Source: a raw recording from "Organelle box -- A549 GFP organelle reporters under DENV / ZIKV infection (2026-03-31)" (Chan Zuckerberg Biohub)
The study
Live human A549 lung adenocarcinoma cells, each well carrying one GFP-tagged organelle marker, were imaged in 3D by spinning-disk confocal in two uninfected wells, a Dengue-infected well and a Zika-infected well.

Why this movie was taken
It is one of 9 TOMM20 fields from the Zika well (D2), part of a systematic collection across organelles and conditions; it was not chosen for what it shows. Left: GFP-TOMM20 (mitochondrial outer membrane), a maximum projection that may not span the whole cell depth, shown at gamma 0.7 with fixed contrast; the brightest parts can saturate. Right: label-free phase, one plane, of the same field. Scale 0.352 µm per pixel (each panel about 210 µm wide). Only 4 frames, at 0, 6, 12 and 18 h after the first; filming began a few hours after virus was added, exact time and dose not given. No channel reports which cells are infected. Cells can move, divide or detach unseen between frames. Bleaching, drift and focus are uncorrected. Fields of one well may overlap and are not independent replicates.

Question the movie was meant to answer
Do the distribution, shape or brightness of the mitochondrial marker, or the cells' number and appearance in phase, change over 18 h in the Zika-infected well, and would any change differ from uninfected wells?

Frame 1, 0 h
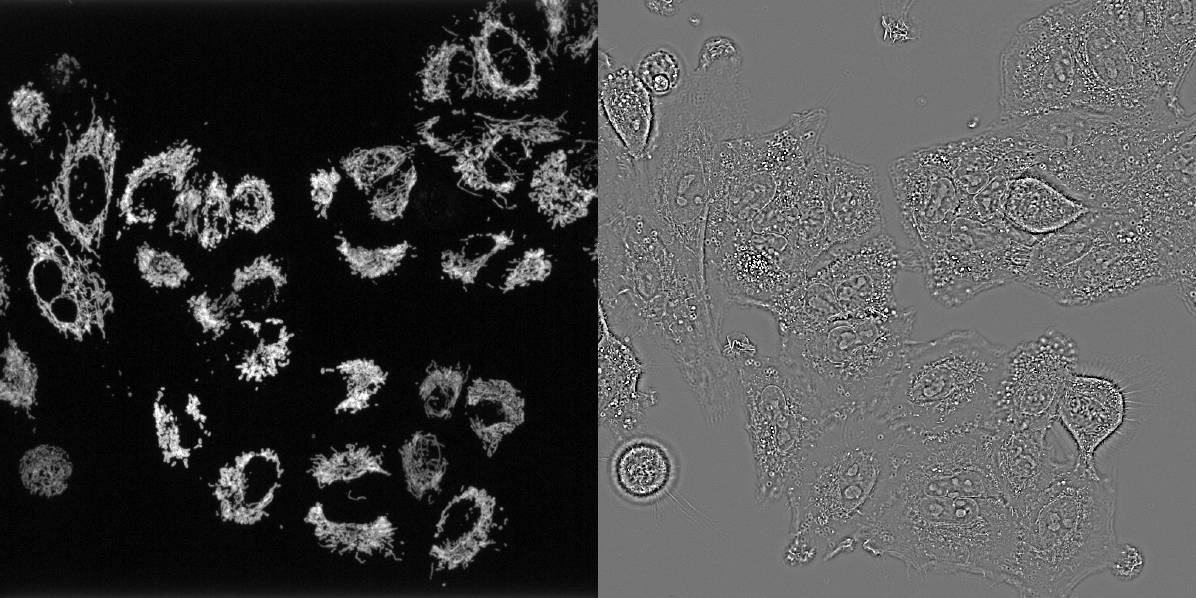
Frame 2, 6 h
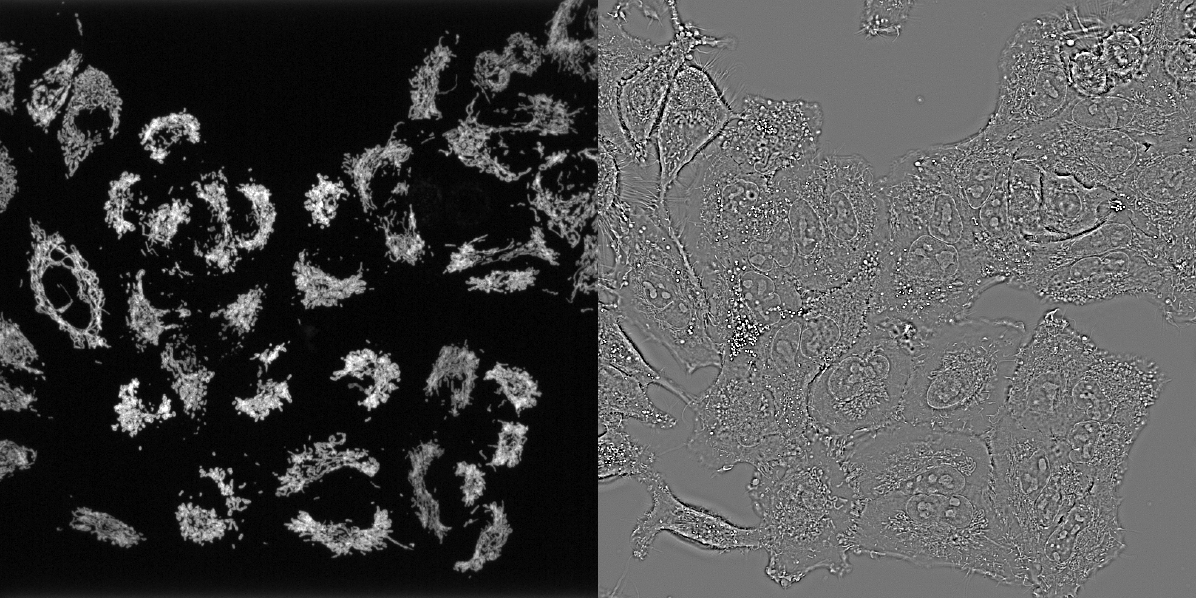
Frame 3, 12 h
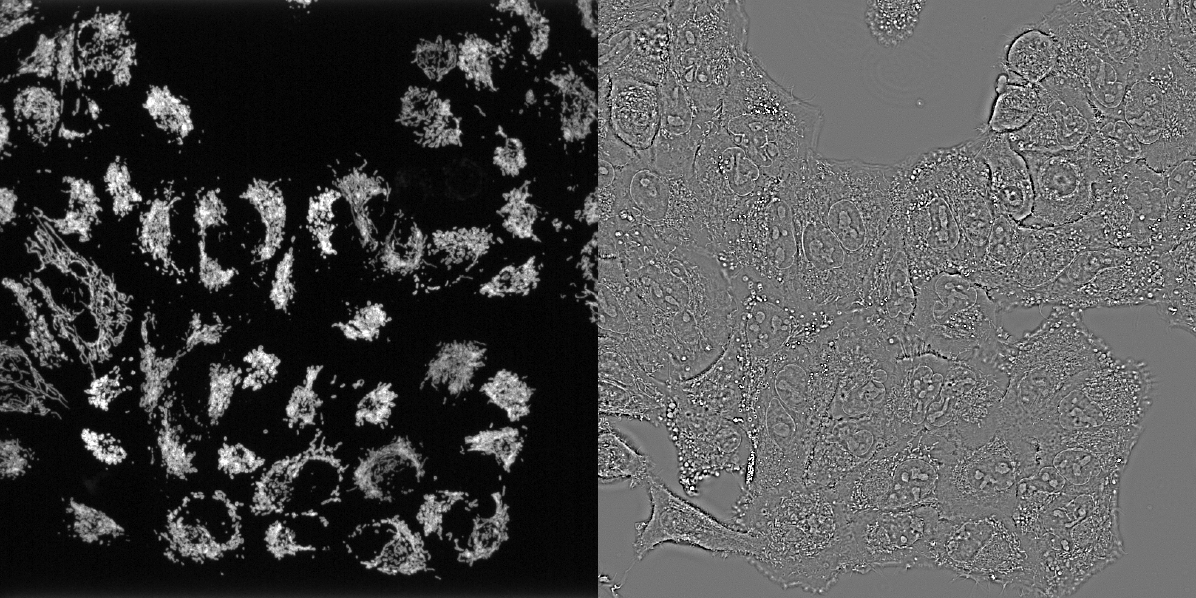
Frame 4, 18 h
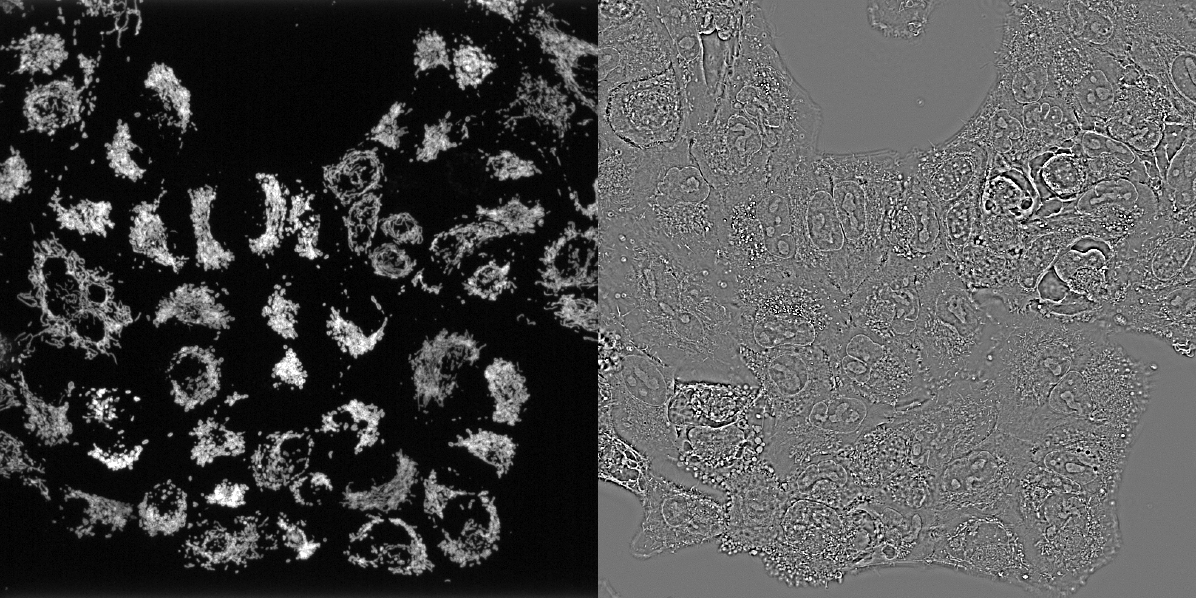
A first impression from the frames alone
Mitochondria shorten and round up across the sheet, unevenly from cell to cell. Frames: many cells hold rods or tubules at 0 h and compact clusters of short, thick pieces by 18 h. The earlier comparison found pieces per mitochondrial area up by about 20% here, and up in two other Zika-well fields but not in three uninfected fields. Knowledge: less fusion, more DRP1 fission or swelling can all do this, and Zika has been reported to fragment mitochondria in neural cells. Inference: a virus or interferon effect is possible. There is only one Zika well, no infection marker, and the contrast weakens under stricter segmentation.

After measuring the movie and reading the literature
Mitochondria split into more pieces, Zika well
Mitochondria in 4 of 4 Zika-well fields separated into more small pieces over 18 hours, more than in 4 of 4 non-Zika fields on whole-field counts, but part of the gap closes when equally crowded areas are compared, and with one Zika well and no infection marker the cause is untested.

What cannot be tested here comes first. Nothing shows which cells are infected, there is one Zika well, and the original 3D stacks are not available. The virus as cause, and fission as mechanism, are therefore inferences.

What is seen: in 4 of 4 Zika-well fields the mitochondria separate into more and smaller pieces over 18 h. Whole-field counts rise 31% in this movie and 32-59% in the other three, against 0-9% in three uninfected fields and one Dengue field. In this movie the share of mitochondrial area in small compact pieces roughly doubles, 0.025 to 0.048, and the tile-bootstrap ratio is 1.28 (1.04-1.56). The measure separates a visibly fragmented cell from a tubular neighbour threefold; the narrow strict thresholds that remove the contrast cannot, so that null says little.

Several measurements cut the claim down. Free-lying mitochondria do not shorten, and their rounding also occurs in uninfected fields. Unevenness between cells does not grow in this movie; the whole distribution moves. Brightness normalisation makes the ranges overlap. Most importantly, a maximum projection can split or merge mitochondria according to how they overlap. Comparing only equally packed areas leaves this movie at x1.15-1.38, but the other Zika fields at x1.11-1.32, while non-Zika fields reach x1.23; one uninfected field rises as much as several Zika fields, including in compact pieces. Projection and packing could thus produce part of the effect. Focus is less likely: after matched blur +20 to +46% remains, against +2 to +9%.

Infection or the innate response to it remains my leading explanation, at about 50%. A well difference unrelated to virus (25%) is serious because the Zika well was already less divided at 0 h. Packing alone gets 15%; drift, focus and brightness share the rest. Four fields of one well are not four replicates, and I quote no p-value.

The record has no paper. The nearest paper I opened, PMC7381349, shows Zika fragmenting TOM20-labelled mitochondria in retinal pigment epithelial cells at 48 h; others report it in neural cells at 24 h and trophoblasts from 4 h, with elongation in some cells. What is left as new is only the A549 cell type and the live time course, and I found no print report of that in a limited search of open papers. This is a probable new case of a known effect. Replicate wells, antigen staining and the 3D stacks would decide it.

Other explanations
1. Well difference unrelated to virus (seeding, position, clone state), about 25%. For: one Zika well, different at 0 h. Against: the uninfected wells and the Dengue well behave alike on whole-field counts. Not excluded.

2. Projection/packing: cells flatten or mitochondria spread, so fewer overlap in the maximum projection and more count as separate; about 15% as the main cause. For: the share of mitochondrial area in the densest bin falls in all 4 Zika fields (e.g. 0.20 to 0.18, 0.21 to 0.17) and matching shrinks the gap. Against: pieces rise at matched packing in all 4 Zika fields; un2_7 also loosens (0.25 to 0.20) with little rise. The 3D stack, not available here, is the needed test.

3. Field-to-field drift in ordinary culture, including crowding, about 5%. For: un1_7 drifts x1.09-1.23 in pieces and x1.6-1.7 in compact pieces. Against: field cover matched pairs differ: ZIKV_7 0.251 to 0.391 gives +46%, un2_7 0.254 to 0.374 gives +8%.

4. Focus or brightness, about 5%. For: sharpness rises in Zika fields; adding it cuts the time-by-Zika coefficient from 0.30 to 0.23. Against: matched blur leaves +20, +34, +23, +46% vs +2 to +9%.

5. Interferon acting on uninfected bystanders: inside the main explanation; cannot be separated.

6. Swelling: skeleton width 1.457 to 1.472 um, so not the main effect.

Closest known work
Nearest: PMC7381349 (opened at passages). Same: outer-membrane TOM20 label; Zika increases fragmented mitochondria (about 54% of cells). Different: retinal pigment epithelial cells, fixed at 48 h, MOI 0.1. Its discussion says DENV blocked mitochondrial fusion in A549 (Yu 2015, not opened) while Huh-7 studies reported elongation with DENV (not opened).

PMC7785723 (opened at passages). Same: Zika, 24 h, short rods and swollen puncta. Different: neural stem cells and SNB-19; MitoTracker; antigen stained; lower MFN2.

PMC10539660 (opened at passages). Same: round, shortened mitochondria from 4 h after Zika, DRP1-dependent, linked to NS4A. Different: JEG-3 trophoblasts; also cites elongation in umbilical cord mesenchymal stem cells.

PMC13288479 (opened at passages). Same: A549, Zika among its viruses. Different: mitochondria shown for West Nile, condensed by 30 h; fragmentation not mentioned in the passages read.

PMC12474462 (opened at passages). Zika alters mitochondrial aspect ratio and roundness in electron micrographs; control described as an astrocyte.

Left as new, if real: the A549 cell type and live time course only.

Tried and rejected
- Isolated-mitochondria length and rounding: no shortening; rounding not Zika-specific.
- Structure-tensor coherence: 0.464 to 0.444, not discriminating from controls.
- Narrow strict thresholds: contrast vanishes, but they fail the positive control. At wide-window 1.2/21, which passes, Zika is 1.05-1.25 and non-Zika 1.00-1.09, overlapping through ZIKV_3.
- Packing-matched comparison, added on review: narrows the effect and lowers my probability. In a check the printed title says 'relative' but packing used a fixed grey level of 40.
- 'Unevenness grows': not supported in the main movie; in ZIKV_7 and ZIKV_3 the rise is mainly in the upper percentiles.
- Automatic extreme-window picking chose near-empty windows; no phase link could be drawn.
- Field overlap: all pair correlations <=0.044, the highest between different wells; none found.
- Viewer refused other3 and other10; they were measured from decoded files only.
- Per-territory regression treats territories as independent; coefficients only.
- Cannot be run here: antigen-matched cells, replicate wells, 3D stacks, mitofusin/DRP1.

